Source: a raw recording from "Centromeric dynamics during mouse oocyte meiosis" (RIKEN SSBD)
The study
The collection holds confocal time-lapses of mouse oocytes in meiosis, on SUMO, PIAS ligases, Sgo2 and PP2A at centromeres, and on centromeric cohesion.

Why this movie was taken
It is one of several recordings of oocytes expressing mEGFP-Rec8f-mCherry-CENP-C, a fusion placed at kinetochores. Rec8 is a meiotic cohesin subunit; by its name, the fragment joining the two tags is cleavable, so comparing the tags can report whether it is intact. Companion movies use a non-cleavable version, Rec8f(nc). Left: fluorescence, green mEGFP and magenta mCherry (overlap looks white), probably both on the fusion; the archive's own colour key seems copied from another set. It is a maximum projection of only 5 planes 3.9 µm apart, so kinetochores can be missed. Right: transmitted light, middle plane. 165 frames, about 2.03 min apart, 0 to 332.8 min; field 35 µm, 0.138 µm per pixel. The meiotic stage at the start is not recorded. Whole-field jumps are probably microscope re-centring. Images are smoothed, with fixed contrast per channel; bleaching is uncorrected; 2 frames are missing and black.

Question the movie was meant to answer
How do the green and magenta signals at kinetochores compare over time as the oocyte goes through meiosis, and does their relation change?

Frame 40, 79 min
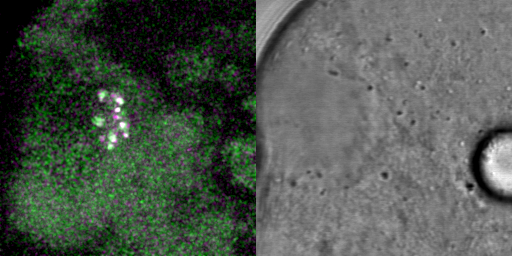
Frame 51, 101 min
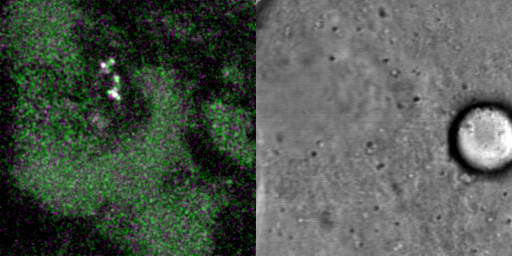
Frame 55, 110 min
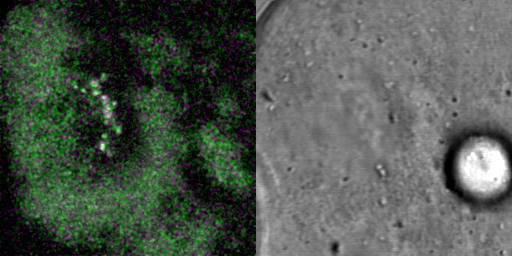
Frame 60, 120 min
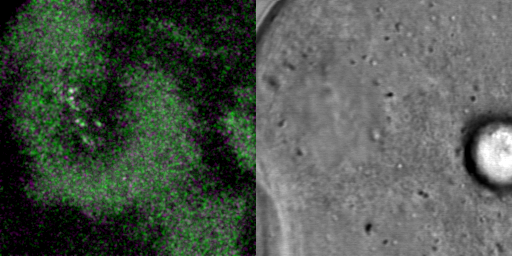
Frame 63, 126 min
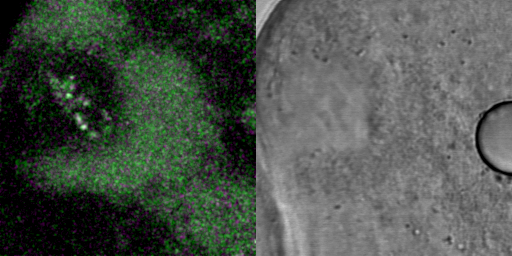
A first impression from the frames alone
The diffuse signal resolves into a sharp-edged domain around the spindle. Seen: the signal is broad after anaphase, shows dark patches from about 75 min, and from about 195 min forms a bright collar around the spindle with large dark regions and a separate bright island beyond. The transmitted view shows continuous cytoplasm there. Inference: a freely soluble protein should not hold such borders without a membrane, so much of this signal may be organelle-bound fusion, mitochondrial autofluorescence, or fusion excluded from an organelle-dense region. It matters because the diffuse mEGFP is used to argue against bleaching and as the supply for reloading. Shadowing or depth sampling could contribute.

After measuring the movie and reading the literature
Cytoplasmic glow around the spindle follows organelle-like zone
In this mouse egg the haze around the chromosomes is confined to a sharp-edged, grainy zone that the polar body largely lacks, which looks more like clustered mitochondria, probably glowing by themselves, than freely floating reporter protein; this was not tested directly.

The haze in this oocyte is not an even background. It fills a bright zone beside or around the spindle, leaves the spindle dark, and stops at a border about 2.5 um wide inside what transmitted light shows as continuous cytoplasm. It is the same in both colours and moves with the cell when the stage re-centres.

The first reader's timing is wrong: the contrast is there from the first frame and stays level. Only the shape changes, closing into a collar around the meiosis II spindle. Such a domain occurs in 4 of 6 oocytes, one of them non-cleavable, and is missing in the two from 160224.

What fills it is not tested: there is no uninjected oocyte, organelle dye, FRAP or stack. Three observations favour organelles. The bright zone is the grainier cytoplasm in all four domain oocytes, clearly in two and weakly in two. Polar-body haze is low in two of three oocytes measured; the third, L10, has uniform haze and a polar body as bright as the oocyte. When kinetochores lose green at anaphase I, the domain's colour balance barely moves, and its slow drift to green also occurs without cleavage.

Other measurements do not help or go against. Haze does not follow kinetochore brightness, but with six oocytes and an imperfect noise calibration this cannot exclude fusion. Magenta shows the same pattern, which flavin alone explains poorly. Domain green rises over time, whereas published flavin signal falls during maturation.

Could the projection have made it? A maximum projection is dark only where all five planes are dark, so it should hide dark areas rather than create them, and kinetochores are seen within dark areas. Sparse planes, cell shape or light loss near the oil droplet may still shape edges: haze dims near the droplet in the main movie and L12, but not in the uniform oocytes. Smoothing broadens the border and cannot create it.

Flavin autofluorescence in mouse oocytes is already described with a dark spindle-shaped space and a weak polar-body patch (PMC12835920), and mitochondria gather near the meiosis I spindle (PMC6959240), though one atlas finds clusters without a perispindle ring (PMC11484396). I therefore favour mitochondrial autofluorescence at about 55%, organelle-bound fusion at about 20%. The source paper could not be found, and the record is silent.

What remains is a caution: haze in these movies should not serve as bleaching reference or as a measure of fusion supply without uninjected oocytes at the same settings.

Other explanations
Fusion bound to organelles (about 20%): fits the same pattern in both tags and the low polar-body haze. Against, weakly: haze does not follow kinetochore brightness (n = 6, inconclusive).
Soluble fusion shut out of part of the cytoplasm (about 15%): fits the rise with time and uniform 160224 haze. Against: the bright area is the grainier one (4 of 4, weak in 2), and polar-body haze is low in 2 of 3.
Cell shape, depth, oil droplet or another optical cause (about 10%): some loss near the droplet is possible; haze on/around it relative to far haze is 0.82/0.81 in main and 0.53/0.73 in L12, but 0.91/0.91 in L5, and 1.29/1.24 and 0.95/0.94 in the uniform oocytes L10 and non-cleavable 160224 L7. So a droplet need not cast a shadow, and dark areas exist before it is near. Kinetochores are bright inside dark areas, so those depths are sampled.
Display or camera pattern: rejected.

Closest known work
Nearest, PMC12835920 (opened): FAD autofluorescence in mouse oocytes, 488 nm laser. It colocalises with MitoTracker (r = 0.95 at GV and MII), leaves a dark spindle-shaped space in meiosis I, is reduced at the periphery in MII and gives a weak patch in the polar body. Same: dark spindle, bright surround, dim polar body. Differs: no fusion, no magenta channel, signal decreases during maturation whereas domain green here rises, and MII signal is called uniformly dispersed, not a collar.
PMC6959240 (opened): mitochondria gather around the meiosis I spindle. Differs: dyes and electron microscopy, meiosis I.
PMC11484396 (opened): mitochondria cluster at MI and more at MII, with no specific perispindle clustering in fresh oocytes, and reports that studies disagree. Same: clustering, variation. Differs: it argues against a constant collar.
PMC8013787, PMC8629431 (not opened): cohesin biology, not haze.
Left as new: only that such a domain lies in the background of this reporter in 4 of 6 oocytes.

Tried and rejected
Onset at frame 38: rejected. Jump test failed once on a software argument, redone. Colour cannot separate autofluorescence from fusion: green/magenta bright 1.6-1.8, dark 1.4-1.9, kinetochore peaks 0.9-1.55. Shot-noise scaling to compare oocytes looked strong at first but weakened when the variance intercept was fitted, so its weight and the autofluorescence probability were lowered. Droplet shadow tested in uniform oocytes: none there, some dimming in L12 and main.

